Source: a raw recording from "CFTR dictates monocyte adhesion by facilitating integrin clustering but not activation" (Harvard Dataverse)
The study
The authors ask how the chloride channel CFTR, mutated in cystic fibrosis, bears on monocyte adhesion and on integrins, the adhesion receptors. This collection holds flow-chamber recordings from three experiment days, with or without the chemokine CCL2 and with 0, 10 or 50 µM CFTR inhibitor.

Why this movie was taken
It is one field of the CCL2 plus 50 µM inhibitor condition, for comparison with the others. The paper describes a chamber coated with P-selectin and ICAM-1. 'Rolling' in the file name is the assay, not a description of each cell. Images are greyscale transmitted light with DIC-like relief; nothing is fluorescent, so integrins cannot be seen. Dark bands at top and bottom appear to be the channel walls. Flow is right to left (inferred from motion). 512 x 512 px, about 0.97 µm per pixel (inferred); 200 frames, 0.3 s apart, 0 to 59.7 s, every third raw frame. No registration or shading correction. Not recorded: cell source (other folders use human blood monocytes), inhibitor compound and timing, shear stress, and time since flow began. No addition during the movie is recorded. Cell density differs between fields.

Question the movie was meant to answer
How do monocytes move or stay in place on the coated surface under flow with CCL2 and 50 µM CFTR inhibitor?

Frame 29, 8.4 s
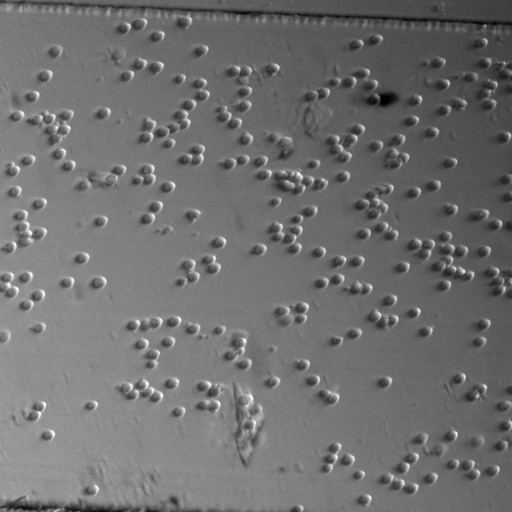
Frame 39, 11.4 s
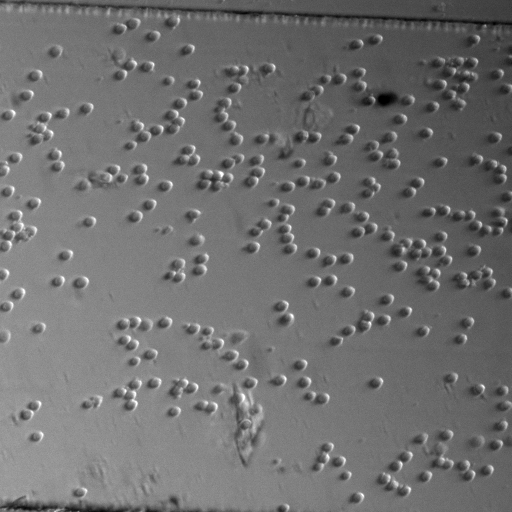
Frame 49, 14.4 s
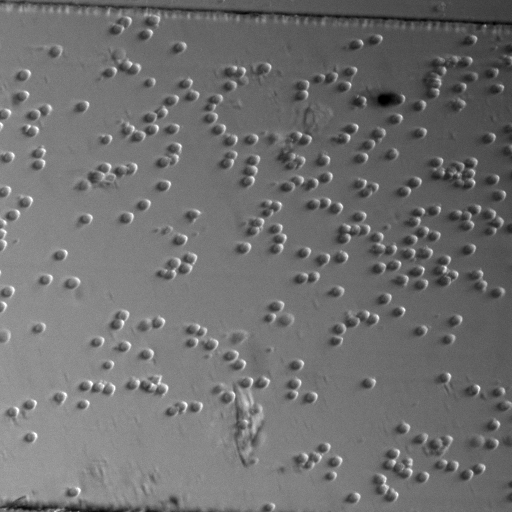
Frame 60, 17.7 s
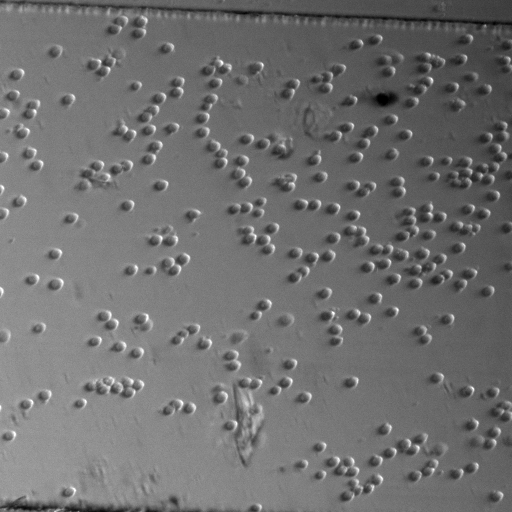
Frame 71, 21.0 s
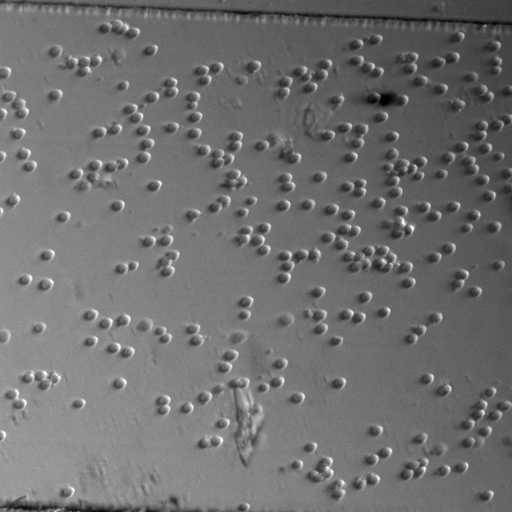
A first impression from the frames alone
Aggregates move by stick-slip linked to cluster shape: flat and slow, piled and often released, then flat again. Seen: clumps creep at rolling speed while side by side in one focal plane, heap up, jump tens of µm (for example 18-21 s, 24-27 s, 41-45 s and 45-48 s), then brake and often unpack into a row. Known: drag rises with height above the wall, and transient selectin bonds share load. Inference: the number of basal cells sets drag per bond, so tipping up could trigger near-simultaneous bond failure and unpacking could restore braking. This is a collective instability that single-cell rolling or arrest scores do not capture. Some piles stayed slow or unpacked in place, so the link is not strict.

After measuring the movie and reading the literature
Heaped monocyte clumps shift or detach more often
Under flow, 48 of 57 monocyte clumps about to shift, rearrange or detach suddenly had overlapping cells, against 22 of 59 matched clumps that stayed put, but a set order of piling, release and flattening was not shown.

The proposed sequence, flat to heaped to released to flat, was not shown. In 18 aggregates that could be traced back 1.8 s, blind overlap scores rose in eight, stayed in five and fell in five. The test favours unchanged clumps, and 19 of 37 could not be traced, through pattern change or the field edge, so an ordered cycle is not excluded either. Tests that would decide it (full frame rate, side view, shear series, selectin blockade) cannot be run here.

What is seen is narrower. Monocytes creep at 2-3 um/s on what the paper describes as P-selectin and ICAM-1, and some form clumps with overlapping cells. Some clumps shift or leave within 0.3 s, one as a streaked ghost at frame 103. Frames just before an abrupt pattern loss were shuffled with matched stable clumps and scored blind. Overlap was present in 48 of 57 events and 22 of 59 controls: 20/26 against 8/26 with CCL2 and inhibitor, 28/31 against 14/33 in fields without CCL2. All 26 events vacating at least 40% of the core overlapped, though that cut was chosen after the first set was unblinded.

Against the reading: nine events began flat; overlap was common in stable controls; the main movie alone is weak (9/13 against 4/13); weak-vacating events in the first set did not differ significantly (p=0.10); the clearest detachment, after frame 102, followed flattening; only two of 13 strong events showed brief flattening afterwards. The clear unpacking at 143-150 happened beside fixed debris. Crowding has no consistent effect, with leaving rates higher for crowded cells in main and lower in field 2.

Could the data handling produce it? Partly. The two-dimensional projection hides height and basal contacts, every third raw frame is kept, and a pattern-loss criterion favours three-dimensional clumps. Patches are not independent and there was one scorer, so p values are optimistic. Drift and duplicated frames are excluded for main; visible displacement of several heaps argues against a pure artefact.

Heaping may be a risk state maintained by earlier movement and collision (a check shows clumps riding over slower cells), with fewer basal tethers carrying more drag. That mechanism is inference.

The nearest paper opened reports single neutrophils jumping when a load-bearing tether breaks. What is left as new is only the association with overlap in clumps, from one day and five informative movies. It says nothing specific about CFTR. The source paper could not be opened.

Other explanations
1. Ordered cycle as proposed (flat and slow, tip up, near-simultaneous failure, unpack, brake). For: frames 22-30 resemble parts of it. Against: 8 up, 5 same, 5 down; frame 102 flattened first; flattening after only 2 of 13 strong events. Not excluded, because the order test favours unchanged clumps and 19/37 were untraced. About 15%.
2. Collision or ongoing movement causes both heaping and shift, with no effect of heaping on release. For: clumps ride over slower cells in frames 106-116; other2 frames 162-171 show heaps already in transit. Against: aggregates at main 91 and 102 and other2 165 leave with no visible impact. Collisions were not scored systematically. About 20%.
3. Selection or scoring artefact: three-dimensional clumps change texture easily, so a pattern-loss criterion favours them, and contraction can count as vacated footprint. For: weak-vacating events in main + field 2 do not differ significantly (p=0.10). Against: weak-vacating events in the second set do (p=0.003), and heaps are visibly displaced in several strips. About 15% as the main cause; probably contributes in any case.
4. Stopping and spreading caused by fixed debris: fits the 144-150 case only.
5. CCL2 or inhibitor effect: not needed, as NA fields without inhibitor (NA 1 and NA 2) show the association; no condition contrast was tested.

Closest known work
Nearest opened: PMC4928115 (passages). Single neutrophils rolling on P-selectin jump forward when one load-bearing tether breaks. Same: sudden jump during selectin rolling. Left as new: an association between overlap in multicellular clumps and sudden shift. Tethers were not seen here.
PMC3281875 (passages): side-view flow around a tumour cell approaching, colliding and aggregating with an adherent neutrophil; position alters local shear. Same: a neighbour alters load. Differs: pairs, no clump release statistics.
Not opened, abstracts only: PMC12687593 (simulated platelet-VWF aggregates lift off beyond a size) and PMC5663538 (rolling persistence on P-selectin).
Seven searches, one of them for the source title, showed no report of heaping against release in leukocyte clumps; they cover only open titles and abstracts.

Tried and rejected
Fine-texture energy followed the illumination gradient. Image metrics did not separate hand-picked flat from piled clumps, so no automatic footprint per cell exists. In a check a template-based pile fraction showed no rise in jump rate (main 0.026, 0.011 and 0.009 across increasing bins), which goes against my reading, but its displacement matches were invalid (correlations above 1) and the pile fraction also counted flat contacts, so it counts neither way. A check returned nothing and was rerun as a check. Two of 66 patches in a check were not displayed and were left out. The 11 event patches of main and field 2 shown in both blind sets got the same score twice, by the same scorer. Not possible here: raw 10 frames/s, side view or confocal, shear and P-selectin series, PSGL-1 or P-selectin blockade, a second scorer, more days.

